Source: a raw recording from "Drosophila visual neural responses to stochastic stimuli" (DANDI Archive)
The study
The authors change ion channel expression in single cell types of the fly's motion-detection circuit and ask how the timing of those inputs relates to the speed tuning of the direction-selective T4 (light edges) and T5 (dark edges) neurons.

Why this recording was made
It is one of many, not chosen for what it shows, and may be uneventful. By its label it is a genetic control: CT1 driver with no manipulation (CT1 is an amacrine cell). A living female fly's optic lobe is imaged by two-photon (930 nm); T4 and T5 carry GCaMP6f, brighter as calcium rises. Left: fluorescence, fixed contrast. Right: dF/F against each pixel's 25th percentile in this clip, black -63.3% to white +449.1%. The clip covers 0 to 59.69 s of a longer session, 195 frames, 4 raw frames averaged in each (about 0.31 s per frame, taking 13 Hz as the true rate). The session included isolated bars, but what was shown during this clip and when is not stored. Scale and orientation unknown. Frames appear already motion-corrected; 21 raw frames were also moved back, so black margins and jumps can occur. Horizontal stripes or uniform flicker are probably stray stimulus light. No structure is labelled.

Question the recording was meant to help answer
How do T4 and T5 neurons respond to visual stimuli in a control fly, for comparison with manipulated flies?

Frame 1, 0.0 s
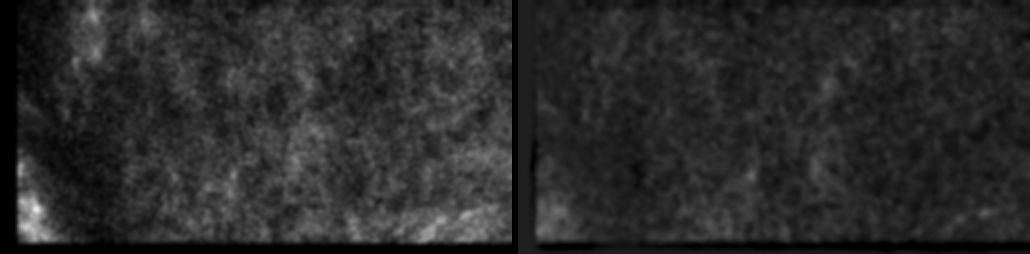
T4 and T5 neurons are the first strongly direction-selective cells in the fly's motion pathway. From other work, T4 dendrites in the medulla compare light-edge inputs from neighbouring points in space, and T5 dendrites in the lobula do the same for dark edges. Each comparison depends on inputs with different time courses, and the wide-field GABAergic cell CT1 contacts both sets of dendrites, column by column, with far more synapses onto T5 than T4 [PMC6338461]. Axons of both types end in four lobula plate layers, each tuned to one direction [PMC6361130]. Changing input kinetics should therefore shift speed tuning; this fly, with the CT1 driver but no manipulation, provides the normal reference. GCaMP6f reports the calcium that rises when a T4 or T5 cell is driven.

At the start most labelled processes sit close to resting calcium: the neuropil mesh is only about 10% above its quiet level, with faint patches that could be weak activity or photon noise. A bright clump at the margin, across a dim zone, is the exception, at nearly 80% above its own quiet level, so it is probably active. The dim zone probably holds few labelled neurites. Raw brightness partly reflects how densely neurites are packed and how much indicator they carry, so only the change from baseline speaks for activity. Neither the layers nor T4 versus T5 can be assigned from this frame.

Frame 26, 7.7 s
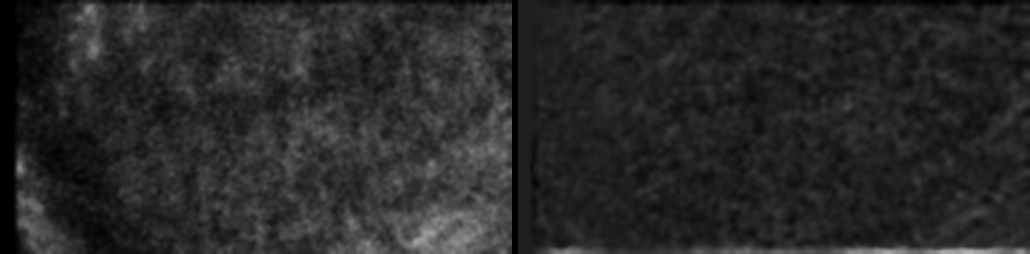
The T4/T5 population gives a brief, weak opening response and then settles to a quiet baseline. The bright clump across the dim zone falls from nearly 80% above its quiet level to about 5% within the first second. The mesh as a whole rises to about 20% at 0.3 s, together with oblique fibres near the margin, and drifts back to baseline by 4 to 5 s. Because the mesh rises before it falls, this is not simple bleaching. Other control flies open with a similar rise at 0.3 s, so the start of scanning or of the display probably drives the cells, and the later fall fits calcium being pumped and buffered away.

A second marginal clump, beside the dim zone, brightens for two frames at 6.2 to 6.5 s and is back down by 7.1 s. It may be a short local response, but the tissue is displaced slightly from about 6.5 to 7.4 s, so I would not call it firmly. The bright strip along the border is a motion-correction edge, not activity.

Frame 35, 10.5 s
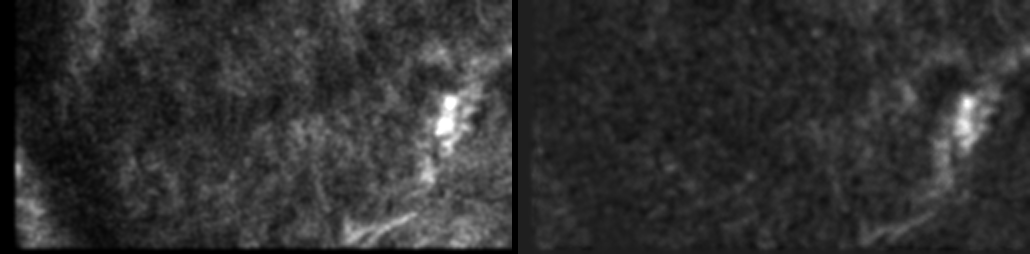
A small group of T4/T5 neurites is now strongly driven while most of the population stays near baseline, the first clear response in this clip. Calcium starts to rise in a cluster of bead-like swellings around 9.2 s, climbs through 9.8 s and is much higher by 10.5 s. A fainter bead next to the cluster follows, and by 10.5 s the raised signal extends along a narrow, broken band toward the neuropil margin, where a thin, straight process stands out.

GCaMP6f can rise within a fraction of a second, so a climb lasting over a second suggests continuing or growing drive, or successive recruitment of neighbouring cells. T4/T5 are known to map visual space retinotopically, so a bar or edge crossing one small region would probably produce such a local band, but the stimulus is unknown. The beads are probably terminals or dendritic branches, and the process a connecting neurite. A focal shift could help explain the process, which replaces a diffuse marginal glow, but not the steady build-up in the beads.

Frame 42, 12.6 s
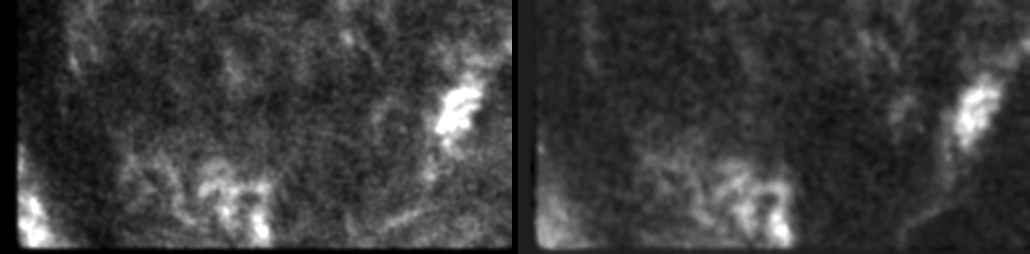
Activity now sweeps through the T4/T5 population: neighbouring groups of neurites are driven one after another, while the rest changes little. Calcium rises first, faintly, in a thin strand beside the dim zone at 11.4 to 11.7 s. It then appears further along the neuropil edge on the clump's side at 12.0 s, strengthens there and spreads into adjoining branches by 12.3 s, and peaks in a further group by 12.6 s as the earlier ones fade. The steady position of the first cluster argues against tissue movement. Because T4/T5 are retinotopic, a bar or edge crossing the visual field would probably recruit them in this order, though the stimulus is unknown.

The first cluster instead stays high for over two seconds, suggesting slower or continuing drive. Beside it, a ring-like neurite group responds only briefly, around 12.0 to 12.3 s. The clump across the dim zone also rises sharply, to about 100% at 12.3 s and 160% at 12.6 s. It does so while the front is moving away from it, so it is probably a separate driven site rather than part of the same line of neurites.

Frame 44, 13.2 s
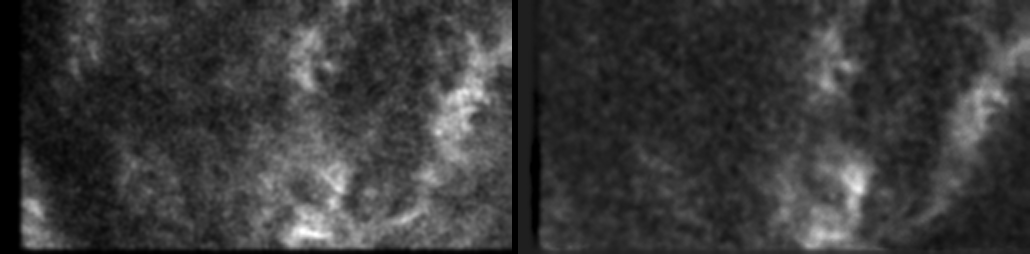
The wave of drive keeps moving through the T4/T5 population, and each group responds only briefly, with calcium above half its peak for about 0.6 s. By 12.9 s calcium is highest in branches just ahead of those that led at 12.6 s. By 13.2 s it has moved further the same way, while the earliest groups are back near baseline. A second group on the far side of the mesh, away from the clump and roughly level with this front, rises at 12.9 s and extends by 13.2 s. Two separated groups active together would fit one long bar or edge crossing the retinotopic map, or two parts of the arbor with the same visual field position, but neither can be confirmed.

The long-lasting first cluster is now declining, as is the clump across the dim zone, so drive there has probably ended and calcium is being cleared. The tissue looks blurred at 13.2 s, probably from brain movement, so the cluster's weaker peak and its apparent spread along the band are uncertain. Blur alone would not carry the front forward.

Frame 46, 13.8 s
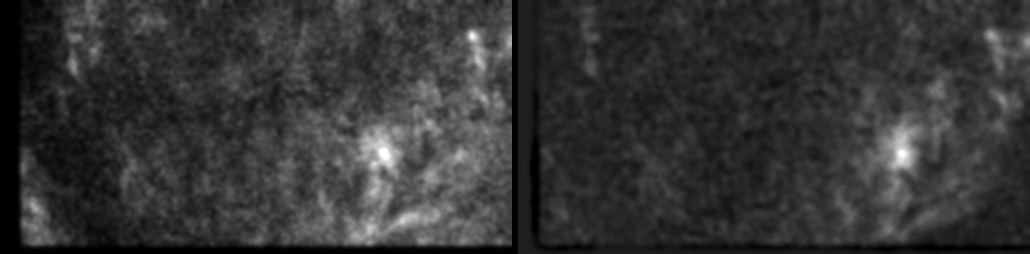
The moving T4/T5 response narrows to one compact site as drive leaves the cells behind it. Between 13.2 and 13.5 s, calcium advances again into branches nearer the long-lasting first cluster. By 13.8 s the front has hardly moved, but calcium has risen in a single bright swelling while the trailing branches fall toward baseline. This probably marks strong local drive in a few neurites, perhaps overlapping dendrites or terminals, as a moving stimulus reaches or stops at their receptive fields.

The group on the far side of the mesh halves by 13.5 s and is near baseline by 13.8 s, the same brief time course as sites along the main front. No neighbouring site takes over there, so it does not form a second moving front. That leaves my long-bar suggestion open: one stimulus could drive both while it covers that position, if few labelled, well-tuned neurites lie next in line on the far side.

The first cluster keeps clearing calcium, leaving only small raised beads. The strand beside the dim zone brightens at 13.5 s and fades over the next half second, too briefly to separate a response from a focal shift.

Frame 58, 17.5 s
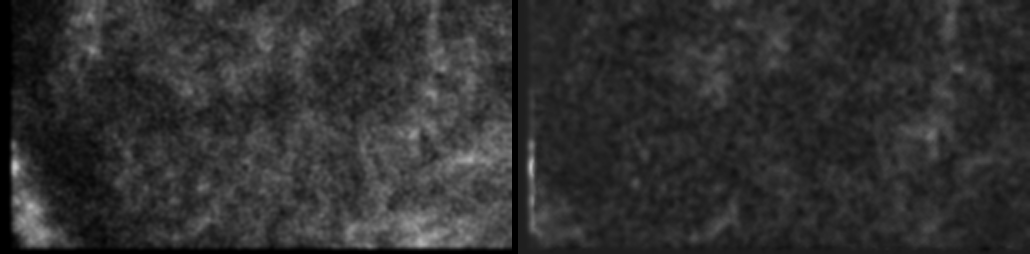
The T4/T5 response moves on from the compact swelling to its last sites, then declines over about two seconds. From 14.2 s calcium is raised in an adjoining band of neurites and, most strongly, in a narrow strand at the far margin in line with it, so the front has carried on past the swelling. Both dim by 15.4 s, brighten at 15.7 s, when the band's beads are clearly more active, and decline again. By 17.5 s the strand is weak, but the band is still clearly above its quiet level and the mesh as a whole stays about 20% above its own. Drive has therefore weakened without fully ending.

The strand's two peaks could mean repeated drive, but thin processes elsewhere also appear at 14.5 and 15.7 s and fade in between. Brain movement in and out of focus probably deepens the dip. The band's rise between those two similar views better supports new drive, perhaps as a stimulus reaches neighbouring receptive fields.

Faint patches on the far side of the mesh are raised from 16.3 s, too weakly to call a response.

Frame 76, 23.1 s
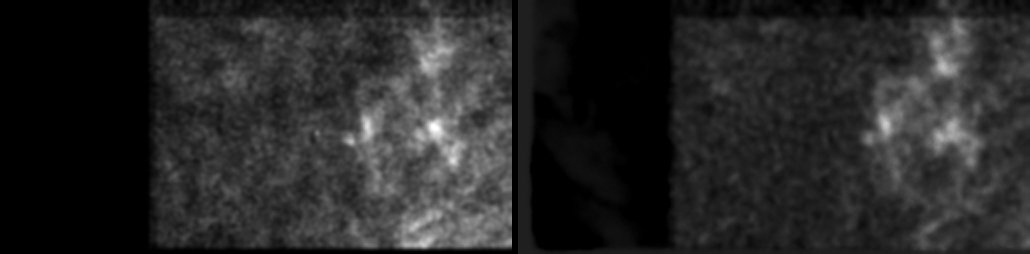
Drive returns to separate T4/T5 neurite groups and ends in a strong local response. From about 18 s, calcium rises in a compact swelling beside the previously active band. It peaks near 19.4 to 19.7 s, stays raised through 21.2 s and fades by 21.5 s, suggesting about three seconds of continuing or repeated drive. On the far side of the mesh, a tortuous neurite is raised around 18.5 s, dips, is brightest at 20.3 s and is back down by 22.2 s. Movement into focus probably sharpens it, and may fully explain the thin curved processes seen from 19.4 to 21.8 s.

By 23.1 s, calcium is much higher in a loose ring of branches around the band and in a group nearer the far margin. The response builds in place, weakly at 22.2 s, further at 22.5 s and strongly by 22.8 s, so it is probably neural, perhaps a stimulus reaching these cells' receptive fields. A large motion correction then blanks the dim zone, its clump and the nearest mesh, so nothing can be said about them.

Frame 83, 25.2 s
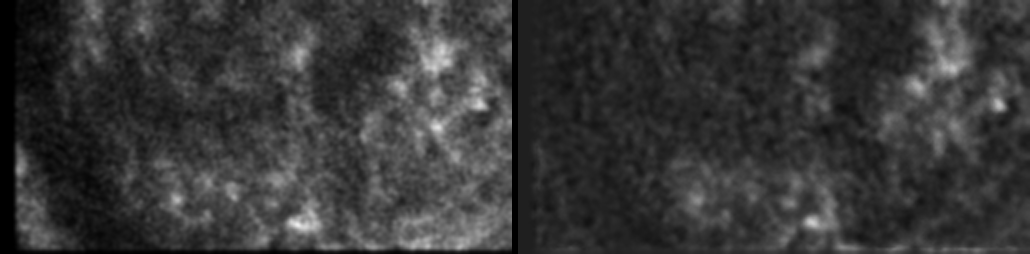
A second wave of drive runs through the T4/T5 population, while the ring responds more slowly. A compact group of beads near the dim zone begins to rise at 24.3 s, at the border of the area blanked by motion correction, and is strongly raised by 24.6 s. Neurites closer still to the dim zone were hidden until then, so the wave may have begun there earlier. By 24.9 s the peak has passed to neighbouring beads further from the dim zone, and by 25.2 s to a small site further still, as the first group fades. A patch on the far side of the mesh, level with this front, rises at 25.2 s.

The wave retraces largely the same strip of neurites as the sweep at 11.4 to 14.5 s, in the same direction and at a similar pace, with the same paired patch. A second bar or edge, or another edge of the same one, crossing the same part of the map is therefore likely, though the stimulus is unknown.

The ring's inner branches peak around 23.4 s and weaken by 24.0 s, while the group nearer the far margin stays raised. Their activity persists in place when the large motion correction ends, which strengthens the neural reading at 23.1 s. The clump across the dim zone is visible again and, unlike in the first sweep, stays near baseline.

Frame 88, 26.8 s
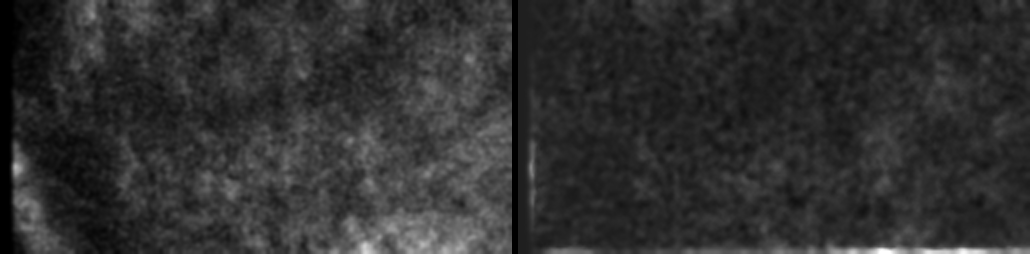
The second wave runs on through the T4/T5 population as a connected band of drive, then ends within about a second. By 25.5 s, calcium has spread from the small leading site into neighbouring branches, and a thin raised path links them to the ring. By 25.8 s the strongest signal has moved along this path toward the ring while the branches behind fall. At 26.2 s it lies further across as a narrower oblique strip, and by 26.5 s only a weak patch remains near the ring, with a second faint one among the beads the wave passed at 24.9 s. An elongated front that shifts across the neuropil would fit a bar or edge crossing the retinotopic map, though the stimulus is unknown.

The patch on the far side of the mesh fades in place by 25.8 s, and no neighbour takes over, as in the first sweep. A site that lights up each time the front is level with it probably shares the front's visual field position, but it does not form a second moving front.

By 26.8 s the population is near baseline, including the ring, as expected if drive has ended and calcium is being cleared. The tissue also looks blurred, so a focal shift probably exaggerates the final drop.

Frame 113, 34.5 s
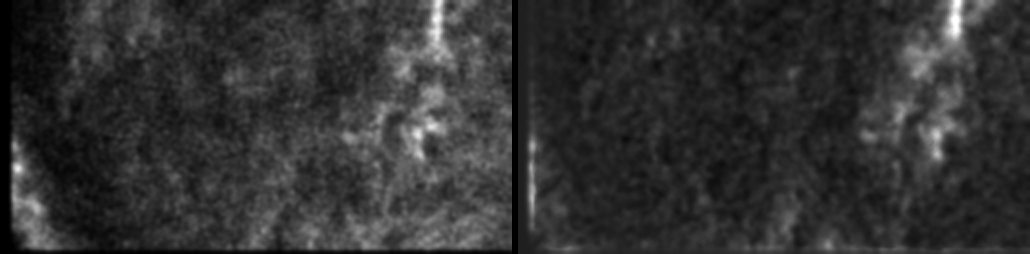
The T4/T5 population stays mostly quiet for about six seconds, then one group of neurites is strongly driven. Only brief local signals interrupt the quiet: a short strand near the far margin around 28.0 s, and a compact group at the clump-side margin from 29.5 to 31.1 s, near baseline at 29.2 and 31.7 s. The latter probably reflects drive to a few cells; the oblique fibres at 28.0 to 29.2 s more likely come into focus. Near-baseline calcium from 32.0 to 33.8 s would fit no effective edge in these receptive fields, but the stimulus is unknown.

At 34.2 s calcium jumps in a straight process at the far margin, and by 34.5 s a branched, beaded group next to it, probably overlapping the earlier band and ring, has joined. This ordered start, at the sites where the first sweep ended, probably marks a stimulus entering this part of the retinotopic map. The little-changed clump across the dim zone argues against a general brightness change, though focus may exaggerate the process. Patches on the clump's side of the mesh rise weakly from 34.2 s, possibly a second driven group.

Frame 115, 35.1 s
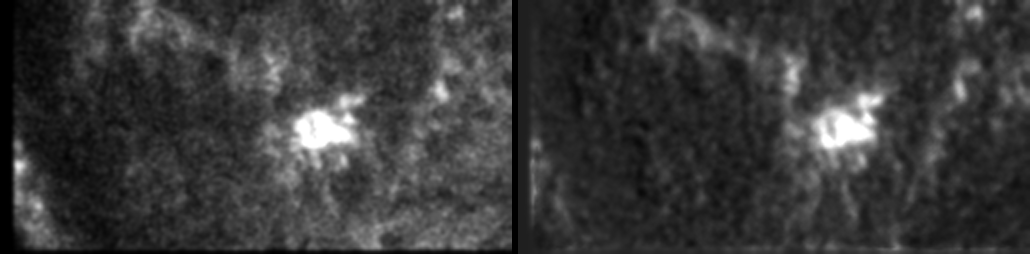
Strong drive passes to a neighbouring group of T4/T5 neurites, travelling in the opposite direction to the two earlier waves. By 34.8 s calcium has jumped in a row of beads on the dim-zone side of the branched group. By 35.1 s the peak has moved further toward the dim zone and filled a compact cluster, reaching the top of the dF/F scale, so its true height is not known, while the earlier branches fall. The near-steady clump across the dim zone argues against a general brightness change. Overlapping terminals or dendrites, driven together by a bar or edge crossing retinotopic inputs, probably sum here. A reversed stimulus could recruit differently tuned subtypes, but its direction is unknown.

A chain of thinner neurites, from near the cluster toward the dim zone along the far side of the mesh, rises more weakly from 34.8 s, possibly a second driven set. The straight process at the far margin halves by 34.8 s and halves again by 35.1 s, the pace at which other sites lose their signal after a front passes, so calcium clearance can explain it without a focal shift. The weak patches on the clump's side fade only slightly.

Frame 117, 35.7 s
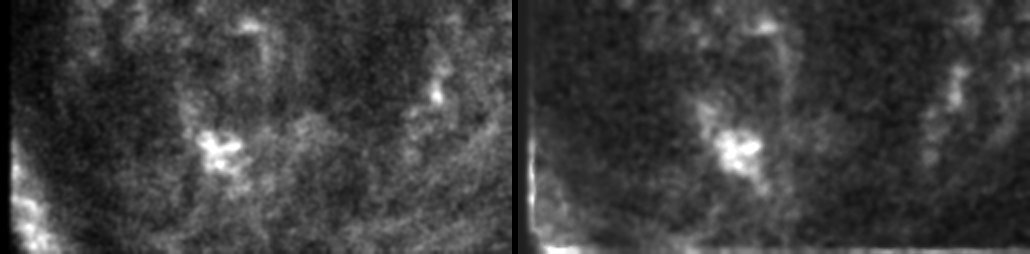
The reversed wave of drive keeps travelling through the T4/T5 population toward the dim zone, and each group stays active for about 0.6 s, as in the earlier waves. By 35.4 s calcium has fallen across most of the saturated cluster, while one bead beside it rises strongly and smaller beads ahead begin to rise. By 35.7 s the peak lies in a compact group where those beads were, and the earlier cluster is close to baseline. A separate bead group away from the dim zone hardly shifts, so this is successive recruitment, not tissue displacement.

This wave runs through a strip further from the clump-side margin than the earlier waves did, with little overlap. That is what differently tuned subtypes in different lobula plate layers would show if a bar or edge now crosses the map the opposite way, although the layers cannot be identified here and the stimulus remains unknown.

The thinner chain loses signal near the dim zone but keeps a curved segment close to the far margin, so a single stimulus driving both is uncertain. The clump across the dim zone rises steeply at 35.7 s, as it did in the first sweep, so it is probably driven again, although oblique fibres also become clearer and a focal shift may contribute.

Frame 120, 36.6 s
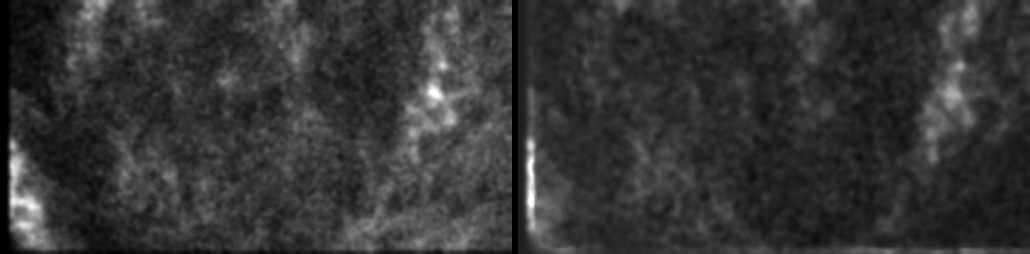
The reversed wave of drive reaches the T4/T5 neurites nearest the dim zone and dies out there. By 36.0 s calcium has collapsed in the compact group and is raised more weakly in a broader set of branches, mostly on its dim-zone side. By 36.3 s only diffuse patches remain, further the same way, and by 36.6 s they are close to baseline. The front weakens as it advances, so the bar or edge, if that is the stimulus, probably drives these last cells less or leaves their receptive fields.

The clump across the dim zone peaks at 36.0 s, at about three times its quiet brightness, and then falls. It began to rise while the front was still well inside the mesh, and in the first sweep it rose as the front moved away, so it does not simply take its turn in the line. It is probably a separately mapped site. A thin curved fibre appears beside it at the same moment, so a focal shift may add to the peak.

The separate bead group away from the dim zone behaves differently: its signal extends along a chain by 36.0 s and persists through 36.6 s. This suggests slower or continuing drive outside the wave, although focus may have exposed more of its beads. The curved segment near the far margin has faded.

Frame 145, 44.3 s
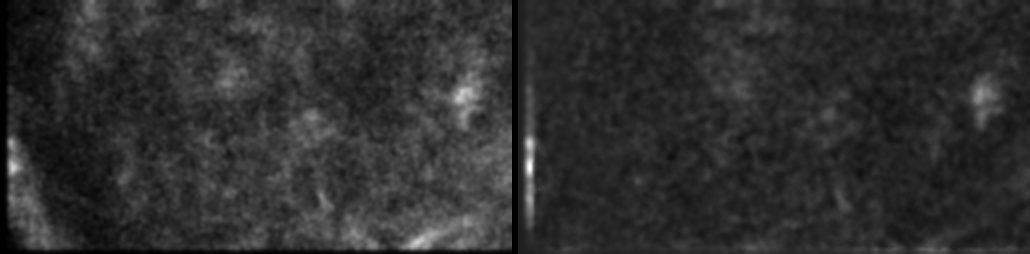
The T4/T5 population shifts from a travelling wave to slower drive that stays in a few places. The bead group away from the dim zone keeps gaining calcium after the wave ends, across several branches until about 38 s. Its activity then narrows to a compact part on the side farther from the dim zone, which peaks again more strongly at 39.7 to 40.0 s and is weak by 41.2 s. The same part rises once more from 42.2 s to a smaller peak at 43.7 s and is still raised at 44.3 s. This supports the slower or continuing drive I suggested at 36.6 s, with repeated input to a few neurites.

A rosette of beads in the mesh is raised at 37.5 to 37.8 s, weakens, and is raised again from 41.5 s to about 43.1 s before fading. A diffuse patch on the far side of the mesh also rises from 41.8 s, peaks at 43.1 s and declines. These two sites may share a stimulus, but they show no ordered spread, and a focal shift could sharpen the rosette. The thin curved process near the clump-side margin, clearest at 37.8 to 39.1 s, is probably also affected by focus.

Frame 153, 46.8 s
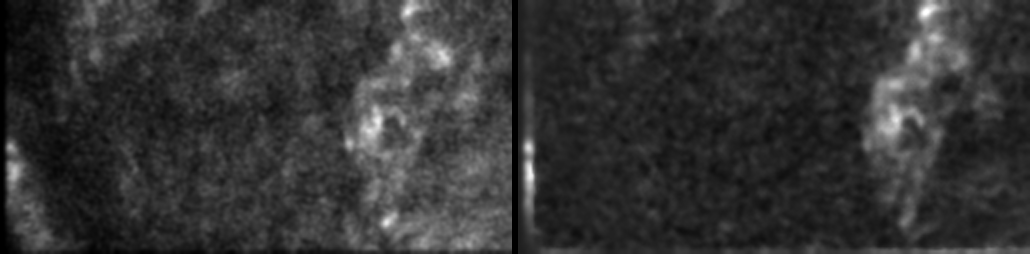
A long, connected band of T4/T5 neurites is abruptly driven, ending the slow, local activity. The compact group active at 44.3 s loses calcium unevenly, with a brief recovery at 45.2 s, and is weak by 46.2 s. The diffuse patch on the far side of the mesh comes and goes, is brightest at 45.8 s and then fades. At 46.5 s calcium jumps in a cluster near the far margin. By 46.8 s the raised signal runs through a beaded chain and a ring-shaped group almost to the clump-side margin, with its strongest parts shifted toward the dim zone as the first bright bead weakens.

Nearly simultaneous recruitment across the width of the neuropil would fit a long bar or edge reaching one strip of the retinotopic map, probably starting another wave toward the dim zone, since the wave at 34.2 s began at the same end. Two frames cannot settle its direction and the stimulus is unknown. The little-changed clump across the dim zone argues against a global brightness change. A focal shift may affect the band's fine outline, but probably not its strong rise.

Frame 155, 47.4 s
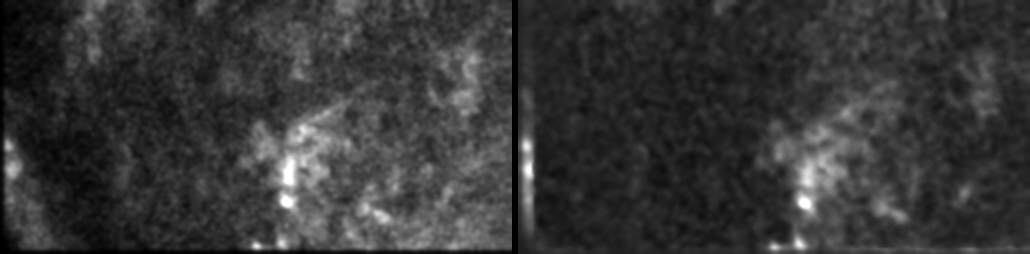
The new wave of drive does travel toward the dim zone, as I suggested at 46.8 s, and the T4/T5 neurites behind it lose their signal within about half a second. By 47.1 s, the cluster near the far margin and much of the ring have dimmed, leaving a compact patch midway across the neuropil, while fainter branches begin to rise on its dim-zone side. By 47.4 s, those branches lead: calcium is high in a short beaded strand and at two small sites by the clump-side margin, while the ring is close to baseline. The rise began before the peak arrived, which fits successive recruitment by a bar or edge crossing the retinotopic map, in the same direction as the wave at 34.2 to 36.6 s.

The tissue is blurred at 47.1 s, so a focal shift probably exaggerates both the dip and the new beads' sharp rise. The clump across the dim zone stays at baseline, unlike in the wave at 34.2 to 36.6 s. A few beads near the clump-side margin behind the front stay moderately raised, probably from slower clearance or continuing drive.

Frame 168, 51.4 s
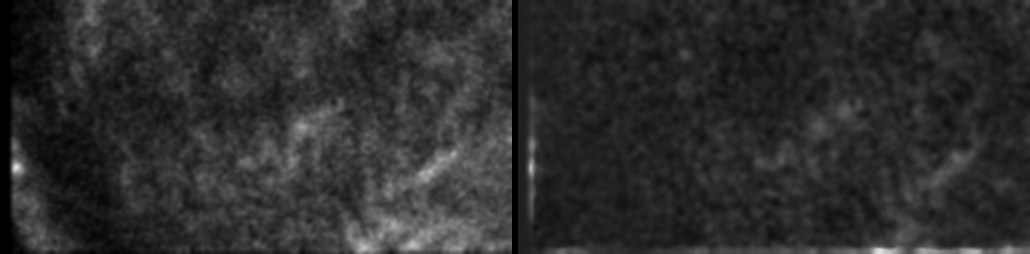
The T4/T5 wave finishes its run toward the dim zone, and the population then returns to a quieter state. At 47.7 s calcium is strongest in a compact branched group, at 48.0 s in branches further toward the dim zone, and at 48.3 s in a small group beside it. By 48.6 s an oblique band lies along the dim zone, strong at its far-margin end and faint toward the clump's side, and by 48.9 to 49.2 s it too has faded. The order and the weakening near the dim zone resemble the wave at 34.2 to 36.6 s, and the two partly share a strip of neurites that the first two waves barely used. A repeated sweep in this direction is likely, though the stimulus is unknown. The clump across the dim zone did not join this time, so the two sweeps probably differ in some way, perhaps in contrast.

The beads left behind the front drop by 48.0 s, weakening my suggestion of continuing drive. Beads close to that site flare at 49.8 to 50.2 s, but oblique fibres replace them by 50.8 s, so a focal shift may explain much of this. The faint mid-mesh patches up to 51.4 s are too weak to call responses.

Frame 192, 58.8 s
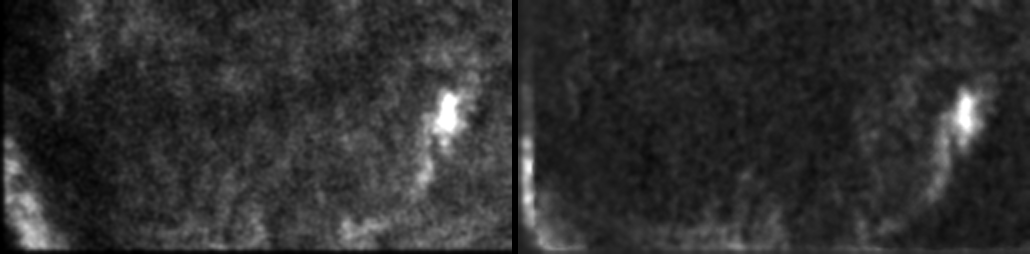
The T4/T5 population stays quiet for about six seconds, then one group of neurites far from the dim zone is strongly driven. From 52.6 to 57.5 s calcium is near baseline almost throughout the mesh. The oblique fibres fade, a small bead near the far margin shows in a single frame at 54.5 s, and a faint patch on the far side is raised around 56.0 s; all are too weak or brief to call firm responses.

From 58.2 to 58.8 s calcium climbs steeply in a compact, beaded cluster, with a weaker curved trail running from it toward the clump-side margin. These are the same neurites, in the same pattern, that gave the first clear response from 9.2 s, about 49 s earlier. They climb faster this time, reaching full strength within about 0.6 s instead of over more than a second. Reactivation of one specific group after so long suggests that the same stimulus has returned to their receptive fields, although the stimulus is unknown. Overlapping terminals or dendrites probably sum in the cluster.

The clump across the dim zone and a diffuse strip along the margin also brighten more weakly, probably partly from brain movement, which would not explain the cluster's much larger rise.

